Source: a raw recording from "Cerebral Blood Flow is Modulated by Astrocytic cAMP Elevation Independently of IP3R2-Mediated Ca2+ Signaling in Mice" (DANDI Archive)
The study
Astrocytes wrap the brain's blood vessels. The authors ask whether raising astrocytic cAMP changes vessel diameter, and whether that needs calcium release through IP3R2. bPAC, a bacterial enzyme that makes cAMP under blue light, is expressed in mouse cortical astrocytes by AAV.

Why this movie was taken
It is one of many recordings, which include control mice and IP3R2 knockouts for comparison; it was not chosen for what it shows. A 12-week-old female bPAC mouse under ketamine-xylazine; the file lists an Itpr2 mutant strain, but the caption does not state her IP3R2 genotype. Somatosensory cortex seen from above, one-photon macroscope. Left: albumin-mScarlet fluorescence in blood plasma (vessels bright). Right: smoothed change from the first 18 s, -5% (black) to +5% (white); bright lines along both walls mean widening, dark lines narrowing, one of each movement. Blue light at 18.9-19.9 s; dimming of all vessels during it is camera leak. Clip 0-119.2 s, 150 frames, about 0.8 s apart, each averaging 4 raw frames (231-830 of 1600). Small sideways shifts corrected, broad brightness changes divided out. Scale not recorded; astrocytes, cAMP and calcium are not visible.

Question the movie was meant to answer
Does the calibre or brightness of surface vessels change after the light pulse, and if so where, when and in which direction?

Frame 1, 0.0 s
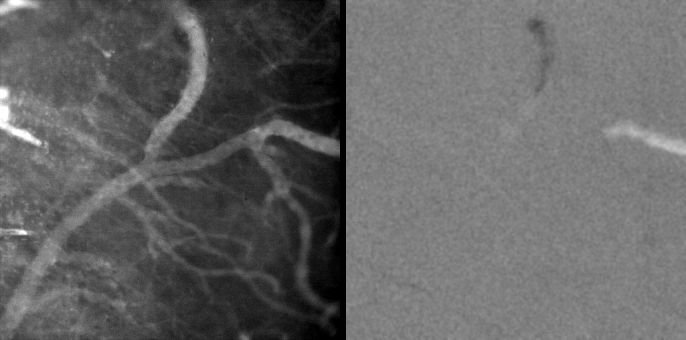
Blood is flowing through a branched network on the surface of somatosensory cortex, with albumin-mScarlet marking the plasma while red cells exclude and absorb the light. Two large limbs meet in one broad trunk, and finer branches spread beside it. The wide, smooth junction could be a converging vein, but without flow direction I cannot settle artery versus vein. In general, arterioles set flow through contractile smooth muscle, while veins are thin-walled and change calibre more passively. Unseen astrocyte endfeet wrap vessels within the cortex and lie beneath the surface vessels. When blue light drives bPAC, astrocytic cAMP should rise; the test is whether a vasoactive signal then reaches the vessel wall, and whether IP3R2 calcium release is needed.

No light has been given, so this is resting anaesthetised circulation. Most vessels match their baseline average and show no paired wall lines, so no calibre change is evident. The plasma signal is already uneven, though: it is raised across the whole lumen of the right-hand limb, ending near its side-branch junction, and lowered along part of the upper limb. Opposite changes filling segments probably reflect shifting plasma-to-red-cell proportions or flow. Such spontaneous fluctuations must be separated from any later response.

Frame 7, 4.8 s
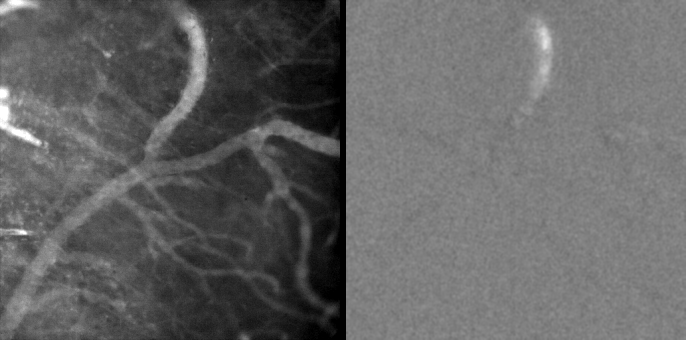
Blood composition or flow is changing in the upper limb without the wall visibly moving, still before any light. The plasma signal there stays below baseline until 3.2 s. At 4.0 s it rises first at the limb's far end while the stretch near the junction is still slightly low, and by 4.8 s the rise has spread along most of the limb. The earlier dimming spread the same way, from the far end at 0.0 s toward the junction by 0.8 s. Two fronts in one direction suggest blood running toward the trunk, favouring a converging vein, though the sampling is coarse.

The fronts are probably plasma-richer or red-cell-richer blood passing through; altered red-cell packing as flow changes is an alternative. The right limb's excess fades along its whole length by 4.0 s, so the limbs are out of step here, which does not yet tell whether they share an input. No paired wall lines appear, and these swings rival the ±5% display range, so a later lumen change alone would not show a bPAC response.

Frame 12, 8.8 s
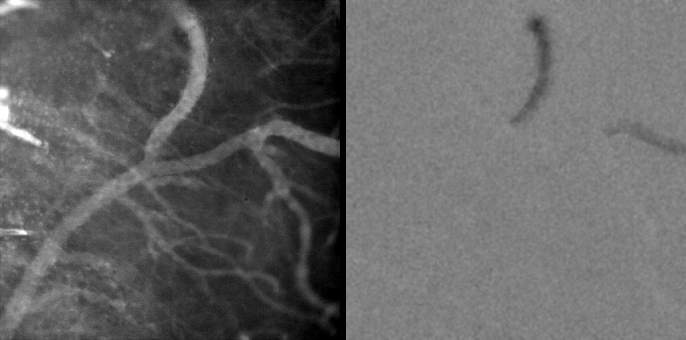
Blood in the upper limb swings from plasma-bright to plasma-dim, still before any light, so this is spontaneous. The raised signal is strongest nearer the junction at 5.6 s while the far end has already faded, and only a faint remnant is left there at 6.4 s. Dimming appears in patches, including the far end, at 7.2 s and deepens along the limb by 8.8 s. The trailing edge again runs toward the junction, as expected if blood of changing red-cell content is being carried that way.

The right limb also dims at 8.0-8.8 s, about a second behind the upper limb and after a faint rise at 5.6 s, so the limbs may share an input, such as slow systemic or flow fluctuations. However, both changes stop abruptly near junctions and the trunk stays unchanged, which weakens the simple converging-vein account unless mixing hides them. Dimming fills the lumen without paired wall lines, so nothing indicates constriction.

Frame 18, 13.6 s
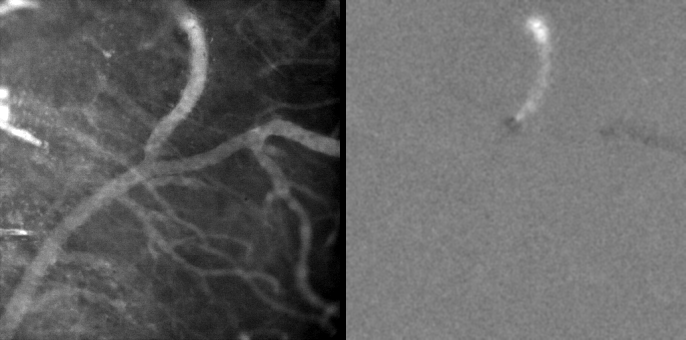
Plasma signal in the upper limb completes another spontaneous swing, still before the light pulse. It is lowest at 9.6 s, recovers to near baseline by 12.0 s, then rises above it by 13.6 s. The last rise was at about 5 s, so the swings recur roughly every 8-9 s, close to the 0.1 Hz vasomotion known in other cortical recordings, though two cycles cannot establish a rhythm. Upstream arterioles may be modulating flow here, but no paired wall lines show this limb's own calibre changing.

The new rise again leads toward the far end and reaches the junction later, while a small dark patch appears at the junction itself, perhaps where two streams meet and their boundary shifts. The trough, however, deepens and lifts along much of the limb together, which favours flow-dependent red-cell packing over a single passing plug. The right limb stays dim until 12.8 s and only then fades toward baseline, so any shared input must act with different delays.

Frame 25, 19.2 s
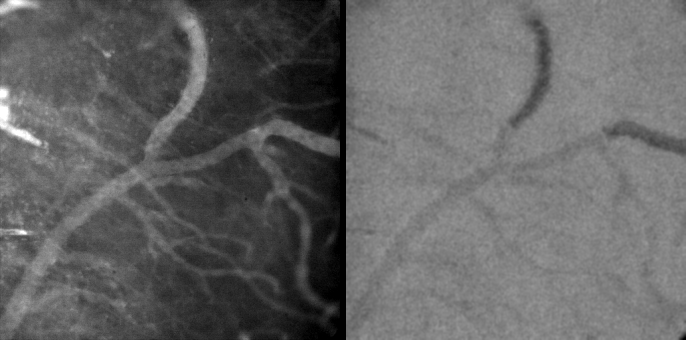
The upper limb's blood turns plasma-poor again before the light reaches bPAC, so this swing is spontaneous. Its plasma signal peaks first at the far end at 14.4 s, along the whole limb at 15.2 s, then fades, and is below baseline by 17.6 s. The peak follows the earlier one by 9-10 s, strengthening the case for a slow flow oscillation. The junction's dark patch vanishes once the bright front arrives, so it may have been plasma-poor blood ahead of that front rather than the stream boundary I suggested.

The right limb sits near baseline from 14.4 to 17.6 s, then dims along its length by 18.4 s, again later than the upper limb.

At 19.2 s the light is on, and the faint dimming of every vessel is camera leak, which also deepens the two limbs. Astrocytic cAMP may be starting to rise, unseen, but no paired wall lines show a calibre response. Any later effect must be judged against these falling limbs.

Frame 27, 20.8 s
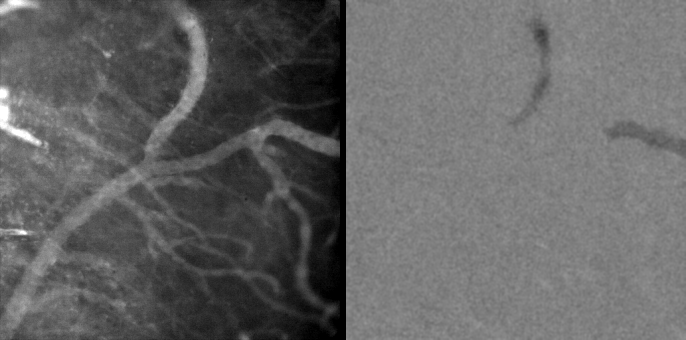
No vessel has visibly responded 0.9 s after the light ended. The trunk and side branches are back at baseline as soon as the pulse stops, confirming that their dimming was leak, and no paired wall lines mark widening or narrowing. Direct depolarisation of mouse cortical astrocytes with channelrhodopsin raised blood flow within about a second [PMC4468581], so astrocytes can act that fast. The cAMP route is probably slower: bPAC must first make cAMP, and a signal must then reach contractile cells and change their tone.

The upper limb is still plasma-poor, but less so than at 19.2 s, only partly because the leak has gone. By 20.8 s its dimming is patchy and narrower, with the far end darker again, a second patch nearer the junction and a paler stretch between. Unevenly mixed blood, with red-cell-rich streams side by side, would explain this better than a moving wall. The trough falls about 9-10 s after the last, so the spontaneous swing appears to continue. The right limb stays dim, easing only slightly.

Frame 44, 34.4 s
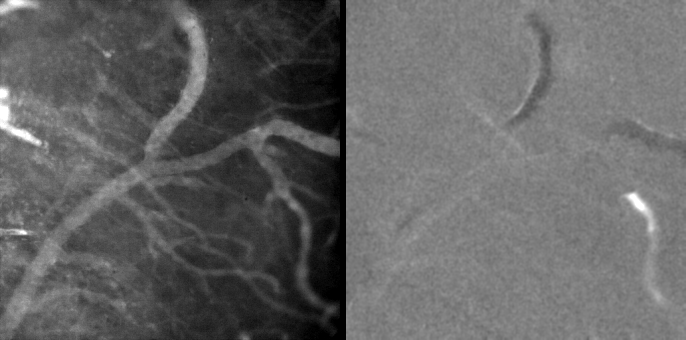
A new change appears in the side branch joining the right limb, starting seconds after the light. Its lower segment is faintly plasma-bright by 25.6-27.2 s and clear by 29.6 s. A stronger rise then starts at its upper end, near a small side-branch junction, at 32.0-32.8 s and has spread down the first part of the segment by 34.4 s, while the lower end has faded. Plasma-richer blood is therefore probably entering at that junction and moving away from the right limb; the abrupt stop at the junction favours altered blood composition over widening.

The upper limb's expected rise comes at 25.6 s, but the following trough fills the limb by 29.6 s and persists at 34.4 s, longer than earlier ones. The right limb recovers almost fully by 32.0 s, then dims again.

Walls also begin to change. From about 27-30 s a bright edge lines one wall of the vessel between the side-branch junction and the trunk; that vessel is about 2% wider by 34.4 s, beyond its earlier fluctuation. A dim, straight vessel crossing beneath the upper limb brightens from about 30 s. The trunk brightens at one wall and darkens at the other, which is mostly sideways movement. Upstream dilation driven by astrocytic cAMP could explain a change 8-10 s after the light, but spontaneous change remains possible.

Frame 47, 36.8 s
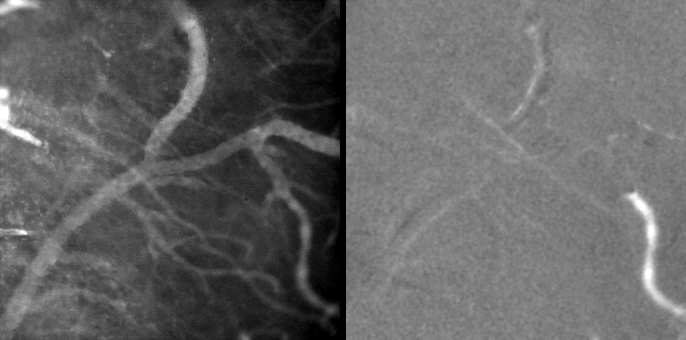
Plasma-richer blood is filling the side branch off the right limb, entering at the small side-branch junction and advancing toward the lower end. The excess reaches mid-branch at 35.2 s, the lower bend at 36.0 s and the far end by 36.8 s, moving away from the right limb. A travelling front fits altered red-cell content better than widening, and no separate wall lines show. The front covers only about five vessel diameters per second, which is probably slow for blood in a surface vessel, so flow here may be sluggish or the front may mark a spreading change in red-cell packing. Flow has probably been redistributed at that junction.

The upper limb stays plasma-poor until 36.0 s, then mostly recovers within one frame, leaving one bright strip beside a faint dark one; the right limb also returns near baseline. The trunk's opposite-signed edges suggest slight movement or shifting streams.

The dim vessel crossing beneath the upper limb reaches its brightest yet, well above its fluctuation before the light, and becomes traceable farther across the cortex. It could be a dilating arteriole about 17 s after the light, too faint to resolve paired walls, but fuller plasma content would look similar.

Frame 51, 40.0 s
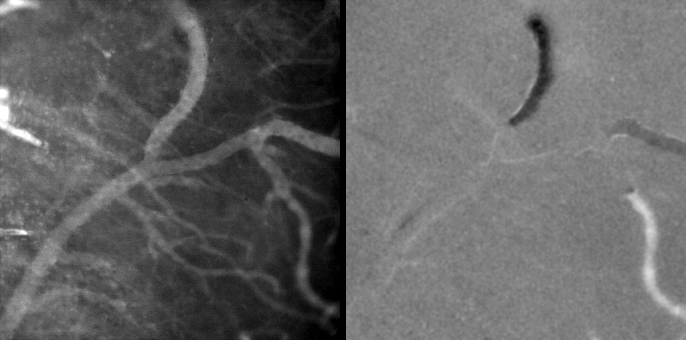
Plasma-poor blood sweeps into the upper limb again about 20 s after the light. The dimming starts at the far end and outer side at 37.6-38.4 s, reaches the junction by 39.2 s and fills nearly the whole lumen by 40.0 s. Plasma-bright blood survives longest as a strip on the inner side near the junction, which suggests red-cell-rich and plasma-rich streams side by side. The right limb dims along its length only at 40.0 s, repeating the lag seen before the light.

The side branch's plasma excess peaks around 36.8-38.4 s and then eases along its whole length, with a small dark patch at its entrance.

The dim crossing vessel weakens to roughly half its peak but stays above its level before the light, so a dilating arteriole is neither confirmed nor excluded. A bright line now follows one wall of the vessel between the side-branch junction and the trunk. That wall has moved outward while the opposite wall stays in place, making the vessel about 2% wider. Pure displacement would have drawn the other wall inward, so slight one-sided widening is likelier, although a plasma-richer stream along that wall could mimic it.

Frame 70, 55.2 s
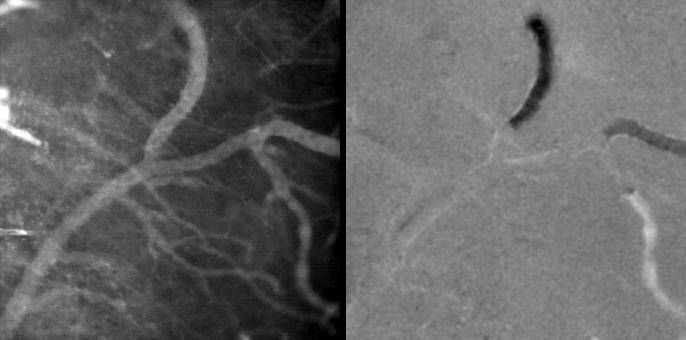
The upper limb has left its 9-10 s swing and settled into a sustained plasma-poor state: its lumen stays dark from 40 to 55.2 s without a rebound, whereas pre-light troughs lasted only a few seconds. The right limb also stays dim, while the side branch stays plasma-bright, easing slightly. Redistributed flow with altered red-cell packing probably explains this, and upstream dilation driven by astrocytic cAMP is possible; slow drift under anaesthesia is another candidate.

The dimming still ends at the same places, in the upper limb close to where the dim straight vessel crosses beneath it. Carried blood should have passed these limits by now, so packing within each segment fits better than travelling plugs. Likewise, the dark patch at the side branch's entrance stays put, so it is not plasma-poor blood advancing.

The vessel between the side-branch junction and the trunk is now about 3% wider, by outward movement of one wall with the other fixed, while small neighbouring branches do not widen. That points to slight, slow widening rather than tissue drift. The trunk differs: its bright edge faces a dark streak, so most of its change is a sideways shift.

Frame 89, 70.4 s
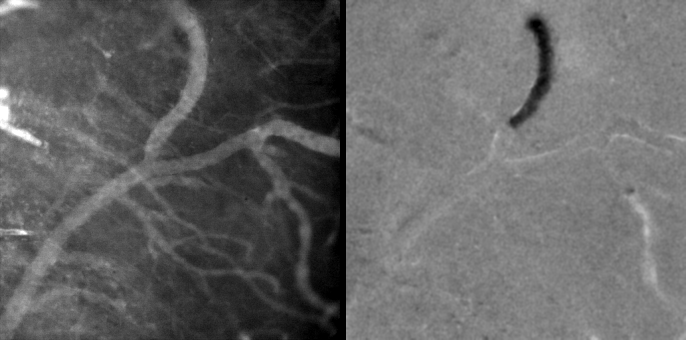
The two limbs now behave differently: the upper one stays plasma-poor throughout, while the right one still swings. The right limb is near baseline at 57.6-60.8 s, dims again by 65.6-68.0 s and mostly recovers by 70.4 s, roughly the earlier slow rhythm. Smaller swings may persist in the upper limb too, since its junction end lightens slightly at 57.6 s. The side branch's plasma excess slowly declines and narrows, as though the redistributed red cells are partly returning.

The right limb shows slight widening. When its lumen matches baseline, so that blood content no longer hides the walls, its outer stretch is about 3% wider at 57.6-60.8 s and again around 70.4 s. Both walls have moved outward, the upper one about twice as far as the lower, and at the bend only the inner wall has moved. Opposite walls moving apart cannot be displacement alone. The vessel between the side-branch junction and the trunk stays about 3% wider by one wall, while the trunk is still mostly shifted sideways. A small, slow dilation some 40-50 s after the light is therefore likely in the right limb; the recording does not show whether astrocytic cAMP, passive filling of a vein or spontaneous change causes it.

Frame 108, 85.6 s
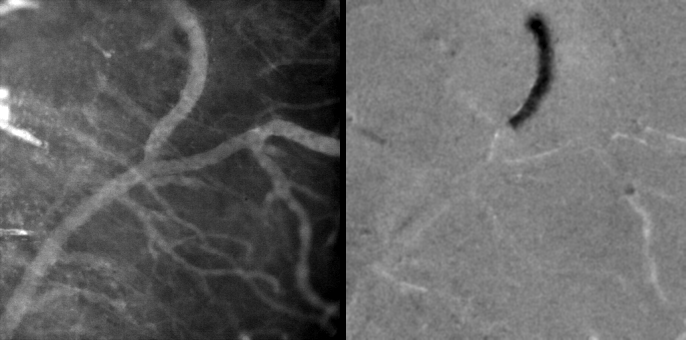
The right limb is still oscillating more than 50 s after the light, while the upper limb stays plasma-poor. The right lumen dims from 72.8 s to 77.6 s, is near baseline at 78.4 s, dims more deeply by 83.2-84.0 s and recovers by 85.6 s. That is roughly a 7-8 s cycle, close to the pre-light rhythm, so the slow fluctuation in flow or red-cell packing survived the pulse. The upper limb lightens slightly at 77.6-78.4 s and darkens again by 83.2 s, suggesting that a weak shared swing rides on its sustained shift.

The right limb's bright edges persist through both phases, so they are not produced by the red-cell swing. When the lumen passes through baseline its outer stretch is still about 3-3.5% wider, with both walls outward and the upper one further, so the slight widening is sustained rather than cyclic. The vessel between the side-branch junction and the trunk is also still about 3% wider. The trunk keeps a dark streak opposite its bright edge, as a sideways shift gives. The side branch's excess narrows further, probably as its redistributed blood slowly re-equilibrates.

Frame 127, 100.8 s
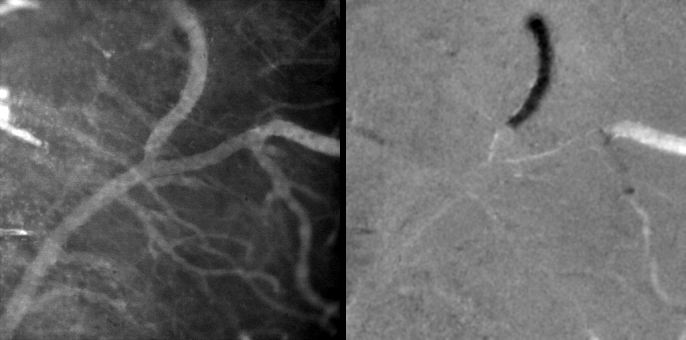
The right limb, until now swinging between plasma-poor and baseline, shifts into a plasma-rich state nearly 70 s after the light. Its signal starts rising at 86.4 s, already fills the lumen by 87.2 s, strengthens at 90.4-92.8 s, eases at 96.0-96.8 s and climbs to its strongest by 100.8 s, always more toward the outer end than at the side-branch junction on this last climb. The dips suggest that the slow rhythm continues on a raised baseline. The upper limb stays plasma-poor, so the limbs have diverged, probably through redistributed flow and red-cell packing.

By 100.8 s the vessel linking the right limb to the side branch has dimmed, as has a spot where they meet. Red cells may now be dividing unevenly there, as is known at other bifurcations; the side branch's own excess keeps fading.

Bright edges on both walls of the right limb show at 88-91 s on top of the brighter lumen, consistent with its earlier slight widening; whole-lumen brightening then hides them, so its calibre cannot be followed. The vessel between the side-branch junction and the trunk has a steady lumen and remains about 3% wider. So late after a one-second pulse, the new plasma-rich state is hard to credit directly to cAMP.

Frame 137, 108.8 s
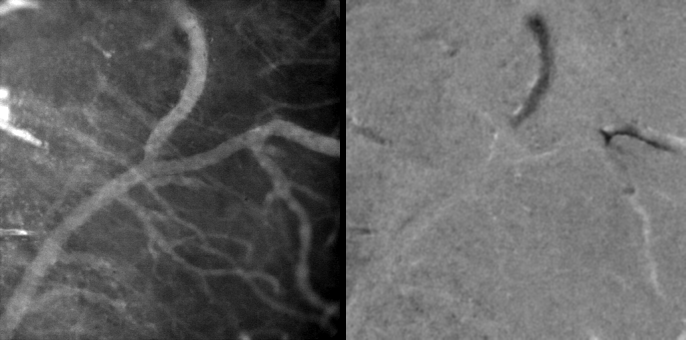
The right limb's plasma-rich phase ends abruptly after about 20 s. Its signal peaks at 102.4 s, eases by 104.8 s and rises again at 106.4-107.2 s, an irregular version of the slow swing. At 108.0 s the excess is lost first at the side-branch junction while the outer stretch is still plasma-rich, and by 108.8 s it has collapsed, so the change spreads outward from the junction. It leaves a dark thread running from the junction along the lower half of the lumen, with paler plasma above it farther out. The thread lies inside the wall rather than on it, so red-cell-rich blood is probably running as a separate stream.

The upper limb partly recovers in the same interval, starting at 108.0 s and leaving a bright strip on its inner side, as at 36.8 s. Simultaneous opposite changes suggest a flow redistribution shared by both limbs.

The right limb's uneven lumen now prevents a fair reading of its calibre. The vessel between the side-branch junction and the trunk, whose lumen is steady, is still about 2-3% wider. The side branch's excess persists, faintly. Almost 90 s after the light, the abrupt switch is hard to attribute to astrocytic cAMP.

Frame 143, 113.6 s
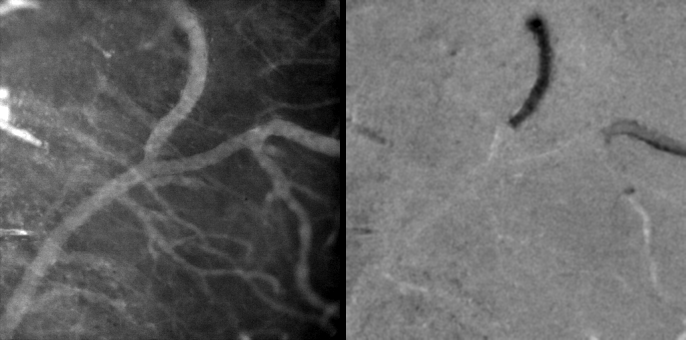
Both limbs return to a plasma-poor state, so the upper limb's recovery was a brief interruption of its sustained shift. Its dimming deepens first at the far end at 110.4 s and then fills the limb. The bright inner strip has nearly gone by 113.6 s, repeating the earlier order.

In the right limb, the dark thread strengthens farther out by 109.6 s, beside plasma-bright blood that has mostly gone by 111.2 s. Having started at the junction, the red-cell-rich stream is probably extending outward. At 111.2-112.0 s dark lines run near both walls around a paler core, the closest match yet to narrowing. The lines lie within the lumen, however; the core then dims near the bend at 112.8 s and the lines become unequal by 113.6 s, so changing blood streams are likelier than a brief constriction.

The side branch stays faintly plasma-rich. The vessel between the side-branch junction and the trunk is still about 2-3% wider, unaffected by these fast swings. More than 90 s after the light, slow slight widening and rapid changes in blood content are thus separate, and only the first could be a lasting change in calibre.

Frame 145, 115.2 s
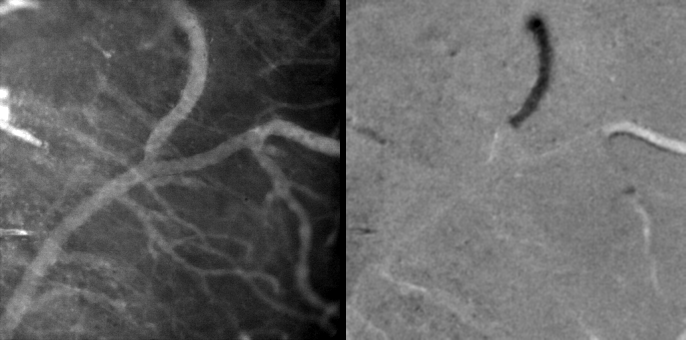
Plasma-rich blood abruptly replaces plasma-poor blood in the right limb, so its return to a plasma-poor state was only a brief trough. At 114.4 s the limb still has its dark lower thread, but the outer end is already back near baseline while the bend is still plasma-poor; by 115.2 s most of the lumen is plasma-bright, most strongly farther out and least at the junction end. The previous rise was at 106.4-107.2 s, so the spacing of about 8 s matches the slow swing. The rise leads at the outer end, as the climbs at 105.6-106.4 s did, whereas the collapse at 108.0 s began at the junction. Plasma-rich and red-cell-rich blood may therefore meet along this limb at a boundary that moves back and forth, although a graded change in red-cell packing would look similar.

The dark lower thread survives this reversal, whereas the upper wall has no dark partner. That argues against narrowing and favours a red-cell-rich stream within the lumen. The upper limb stays plasma-poor, easing slightly, and the side branch's excess is fainter. Nothing in this switch itself points to a calibre response to astrocytic cAMP.

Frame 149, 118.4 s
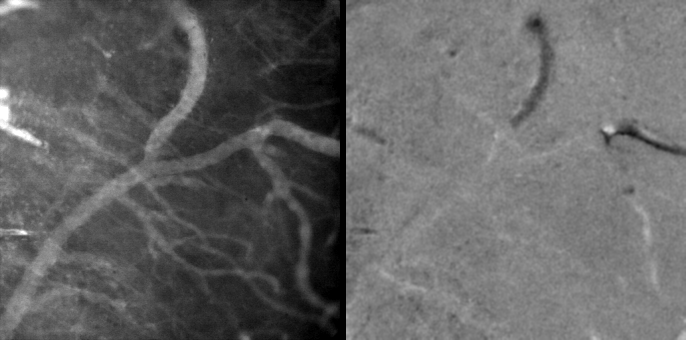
The right limb's plasma-rich phase ends and red-cell-rich blood probably takes its place, starting at the side-branch junction. The lumen stays plasma-bright through 116.8 s. At 117.6 s the excess is lost near the junction but persists farther out, and by 118.4 s a dark thread runs along the limb's lower side. This order repeats the collapse at 108.0-108.8 s and supports a front moving outward from the junction, although the change could also be a progressive shift of streams. The collapses are about 10 s apart, so the slow swing continues.

The thread had faded by 116.8 s before re-forming, so it is not a lasting stream. It again lies inside the lumen, and the upper wall has not moved, so displacement explains little of it; the bright spot at the junction may be a pocket of plasma-rich blood.

The upper limb lightens from 117.6 s and markedly by 118.4 s, again as the right limb collapses, which fits shared flow redistribution. The side branch keeps its faint excess. Near the end of the recording, blood content has changed repeatedly, while the vessel between the side-branch junction and the trunk remains about 2% wider; that slow change cannot be tied to astrocytic cAMP from this movie alone.

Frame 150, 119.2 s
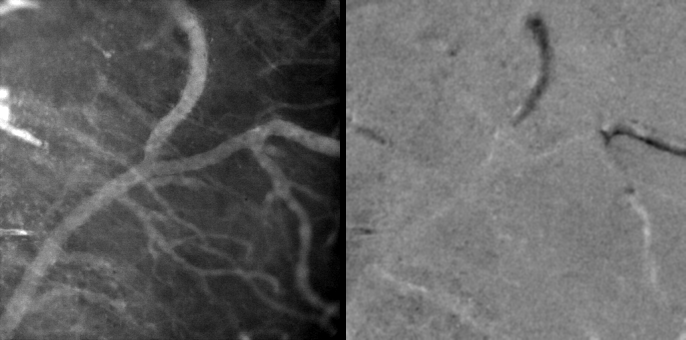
Red-cell-rich blood still occupies the right limb's lower side as the recording ends. Its dark thread runs unbroken from the side-branch junction outward, while a pale strip of plasma persists along part of the upper side. The bright spot at the junction has nearly vanished within one frame while the thread stays, so that spot was probably a pocket of plasma-rich blood rather than a sign of displacement.

The upper limb keeps the partial recovery it gained as the right limb collapsed: it is paler than through most of the last minute, with a bright inner strip near the junction, and has dimmed again only toward its far end. Both limbs are below baseline, but their last two abrupt changes went in opposite directions at the same moment, which fits flow shared between them.

Over the whole movie, blood content changed far more than calibre: after the light, the upper limb became mostly plasma-poor and the side branch plasma-rich, on top of swings present beforehand. Slight widening, about 3% in the right limb's outer stretch and in the vessel joining it to the trunk, developed slowly and has partly subsided in the latter. Without her IP3R2 genotype or a recording of her without light, neither astrocytic cAMP nor its dependence on IP3R2 can be credited or excluded.

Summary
Vessels on the surface of somatosensory cortex carry plasma marked by albumin-mScarlet; red cells exclude it, so lumen brightness probably tracks red-cell packing as well as lumen depth. Astrocyte cAMP could, in principle, change arteriolar tone and so redistribute flow.

Before the light, the upper limb swung between plasma-rich and plasma-poor about every 8-10 s, and the right limb followed with a lag of one to two seconds. During the pulse (19.2 s) all vessels dimmed through camera leak, which was gone by 20.8 s. The side branch then became faintly plasma-rich from 25.6 s; a stronger front entered at its upper end at about 33 s and ran away from the right limb, peaking near 37-38 s before a slow decline. The upper limb stayed mostly plasma-poor from about 29 s, recovering briefly near 36.8 s and partly near 108 and 118 s. The right limb kept swinging, with plasma-rich phases at about 86-108 and 115-117 s. Slight widening began about 8-10 s after the light in the vessel between the side-branch junction and the trunk, reached about 3% by 50 s and was about 2% at the end. The right limb's outer stretch was about 3% wider by 57-86 s.

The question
The movie answers partly. Brightness clearly changed after the light: the side branch rose and the upper limb fell from roughly 6-10 s after the pulse, and both shifts are strong at 55.2 s. Calibre changed little, in the widening direction. The right limb's outer stretch widened with both walls moving outward, unequally, seen when its lumen matched baseline (57.6, 70.4, 85.6 s). The vessel joining it to the trunk widened by one wall with the other in place (55.2 s). The trunk's bright edge faces a dark streak, so it mostly shifted sideways. The paired dark lines at 111-112 s lay inside the lumen and were not constriction. Two other bPAC mice show far clearer paired bright walls at about 26-60 s, whereas two control mice show none, so this mouse's response, if it is one, is weak. Plasma swings before the light (0.0-18.4 s), which a control mouse also shows in places, and her unstated IP3R2 genotype mean that neither a cAMP effect nor its IP3R2 dependence can be judged here.

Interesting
1. The two limbs show a slow swing of about 8-10 s that outlasts the pulse, with the right limb lagging before the light. It could reflect upstream arteriolar vasomotion. I am confident of the swings, less so of their cause. Longer no-light recordings with arteriole diameter, breathing and blood pressure would test it.

2. Brightness changes stop at the same places throughout, in the upper limb close to where a dim straight vessel crosses beneath it, and the side branch can be plasma-rich while the upper limb is plasma-poor (55.2 s). The side branch's front moved only about five vessel diameters per second. Blood carried past should not keep so sharp a limit, so segment-by-segment red-cell packing in sluggish flow is possible; uneven red-cell partition or depth are alternatives. The boundaries are clear, the mechanism uncertain. Labelled red cells and line-scan velocities would test it.

3. In the right limb, losses of plasma signal begin at the side-branch junction (108.0, 117.6 s), whereas several late rises lead at the outer end (105.6, 115.2 s), and a dark thread runs inside the lumen beside paler plasma (108.8, 119.2 s). Two bloods may meet there at a boundary that moves back and forth, with moderate confidence. Fast two-photon cross-sections with labelled red cells would test it.

